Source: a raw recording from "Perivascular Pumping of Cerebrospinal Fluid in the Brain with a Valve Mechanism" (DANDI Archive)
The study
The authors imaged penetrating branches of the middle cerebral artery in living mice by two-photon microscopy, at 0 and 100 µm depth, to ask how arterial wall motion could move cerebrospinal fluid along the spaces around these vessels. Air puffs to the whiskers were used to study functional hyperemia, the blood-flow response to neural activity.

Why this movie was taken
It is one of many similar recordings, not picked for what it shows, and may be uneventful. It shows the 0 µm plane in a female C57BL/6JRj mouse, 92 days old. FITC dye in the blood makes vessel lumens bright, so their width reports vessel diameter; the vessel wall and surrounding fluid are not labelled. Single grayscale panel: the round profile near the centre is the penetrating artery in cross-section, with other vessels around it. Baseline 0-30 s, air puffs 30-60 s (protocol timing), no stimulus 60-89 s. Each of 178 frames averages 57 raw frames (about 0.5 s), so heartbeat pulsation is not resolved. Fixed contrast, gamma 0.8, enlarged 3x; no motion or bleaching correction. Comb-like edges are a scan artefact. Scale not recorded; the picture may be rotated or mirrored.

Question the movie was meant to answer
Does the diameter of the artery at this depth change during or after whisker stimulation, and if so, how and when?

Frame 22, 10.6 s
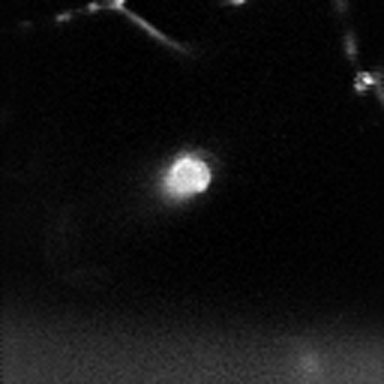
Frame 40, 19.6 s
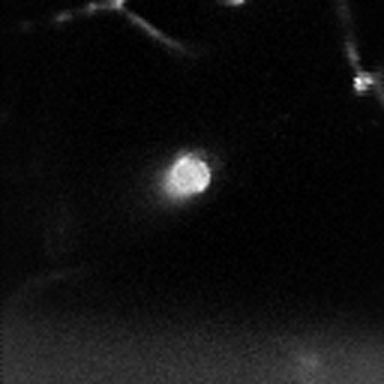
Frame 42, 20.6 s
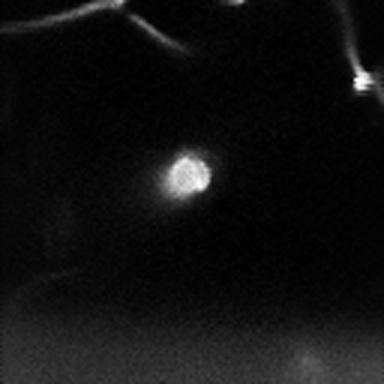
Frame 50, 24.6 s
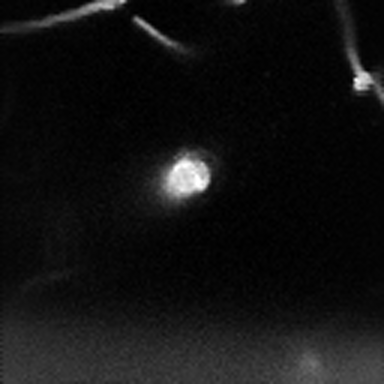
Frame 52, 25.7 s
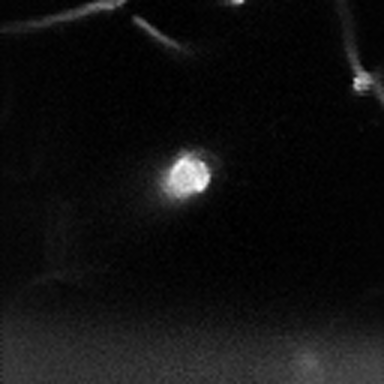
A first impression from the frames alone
Two apparently separate small vessels regain smooth flow within the same half second. Seen: between 19.6 and 20.1 s the fork arm changes from beads to a smooth line, and the edge vessel's grains merge with its feeding segment. Both stay smooth. No puff was scheduled, and the artery's width did not visibly change. Inference: a shared upstream segment was released, or a brief rise in driving pressure (heart, breathing or movement) mobilised both. A plug leaving each vessel independently would have to coincide by chance. The vessels were not fully coupled beforehand: plasma crept in the edge vessel at about 9.5-13 s while the fork arm's beads stayed fixed.

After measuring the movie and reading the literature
Two stalled brain vessels restart within half a second
In one of six recordings, two small brain vessels on opposite sides of an artery, in which blood had been standing still, began flowing again within about half a second of each other before any scheduled stimulus; why they did so together is untested.

What could not be tested comes first. The cause needs raw 113 Hz frames, a z-stack, and pulse or breathing records; none was available. The test that could be run, looking for a second joint restart, came out negative: 0 of 5 other movies.

What is seen is one event in one of six movies. Dye fills the plasma, so a flowing capillary looks smooth and a stalled one looks beaded. The left arm of a fork slowed over about 5 s and then stood nearly still for about 15 s. A second vessel at the right edge was beaded from the start. Scored for pattern alone, both were about a third smooth in frame 40 and at least 85% smooth in frame 41. The first reader's observation is therefore confirmed for two vessels. Because each frame averages 57 raw frames, "together" means within about 0.5 s; averaging cannot make beads that stay fixed for many frames.

A scan of all step times makes frame 41 the strongest in the movie, mostly from these two vessels. A left-edge patch steps in the same frame, but it dimmed as the fork stalled and may be the same vessel, so I do not count it. The other fork arm changed the opposite way: a dark gap formed at its mouth. Movement at the event was below the movie's median step and the artery did not clearly widen.

Several measurements go against a shared release. The edge column crept about 8 px while the fork hardly moved, and their small displacements were not positively correlated. A lower-left capillary did not join, and a bottom-right patch lagged. At 100 µm in the same mouse, the two clear restarts were far apart, at frames 52 and 129; in recording 3 one arm stalled alone. In favour of a pressure transient, beads shifted slightly and background brightness dipped just before the restart, although such dips recur.

I put release of a shared off-plane resistance at about 50%, a small pressure transient at 28% and coincidence at 20%. The pair was chosen after the fact, so the 1.7% chance for a given pair understates coincidence.

Stalls, repeated stalling, clearance around arterial dilation and redistribution are published; the nearest opened paper is PMC10495839. What remains is one half-second pairing, unreplicated. The source paper could not be opened.

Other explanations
1. Small, brief rise in driving pressure (heart, breathing, arousal): about 28%. For: beads shift slightly in frames 38-40 before full restart (fork -0.5, -1.0, -1.5; edge +0.25, +0.75, +1.5 px); brightness of the bottom region dips at frames 39-41 (43.8, 43.5, 43.7 against 46-47 just before, overall sd 1.27); the diagonal mouth partly opens at frame 89, just before the jerk at frame 90, so transients may affect flow here. Against: such dips recur through the movie, bead shifts are near the motion scale, no artery widening, no joint restart elsewhere.
2. Independent restarts coinciding: about 20%. For: stalls are frequent in this mouse and both clear restarts at 100 µm were separate. One restart each in 178 frames agrees within one frame with chance about 3/178 = 1.7% for a given pair (my calculation), but the pair was picked after the fact, so the fair figure is higher. Against: simultaneous closing of the diagonal mouth, though that joins the same junction as the fork and is not independent.
3. Focus, drift, splice or display artefact: about 2%. Change is lasting, of opposite sign in neighbouring vessels, and absent from the artery and control areas.
AVERAGING: each frame averages 57 raw frames, so it cannot create stationary beads lasting many frames, but it does hide any order or delay shorter than about 0.5 s. "Together" means only within that limit. The clip's start cuts off the onset of the edge stall.

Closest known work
Nearest: PMC10495839 (opened, passages). Bessel two-photon imaging at 0.57 Hz of about 200 capillaries; stalls are stationary cell shadows, most under 8 s, some capillaries stall repeatedly, and stall prevalence falls around large artery dilations, attributed to increased flow and pressure. Same: stall signature, repetition, a cause able to clear several vessels. Differs: averaged, dilation-linked; here one pair within 0.5 s and no clear dilation.
PMC12340613 (opened, passages): single stalls change flux in some neighbours by redistribution. Differs: no joint restart in passages read.
PMC8421069 (opened, passages): simulation; occlusion lowers flow in most nearby capillaries, full stop in adjacent vessels is rare, reversal more common. Same: network coupling. Differs: simulation, and it counts somewhat against a joint full stop from one plug.
Left as new: only the half-second pairing in one movie. Erdener et al. 2019 on stalling segments was unavailable.

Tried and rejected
Edge leading by about 0.3 s: seen with a fixed template, lost in shift-tolerant scoring. One unbranched series: rejected by separate creep. In-plane movement or clear artery dilation as trigger: not seen. Third independent vessel: left-edge patch not accepted, as it dims with the fork stall. Lower-left capillary joining: no step at 41. Joint event at 100 µm: the arc's pattern change at frames 130-131 lies beside the other vessel's restart at 129, but the arc was already flowing, so it is not a co-restart; it may hint at coupling and was not followed up.

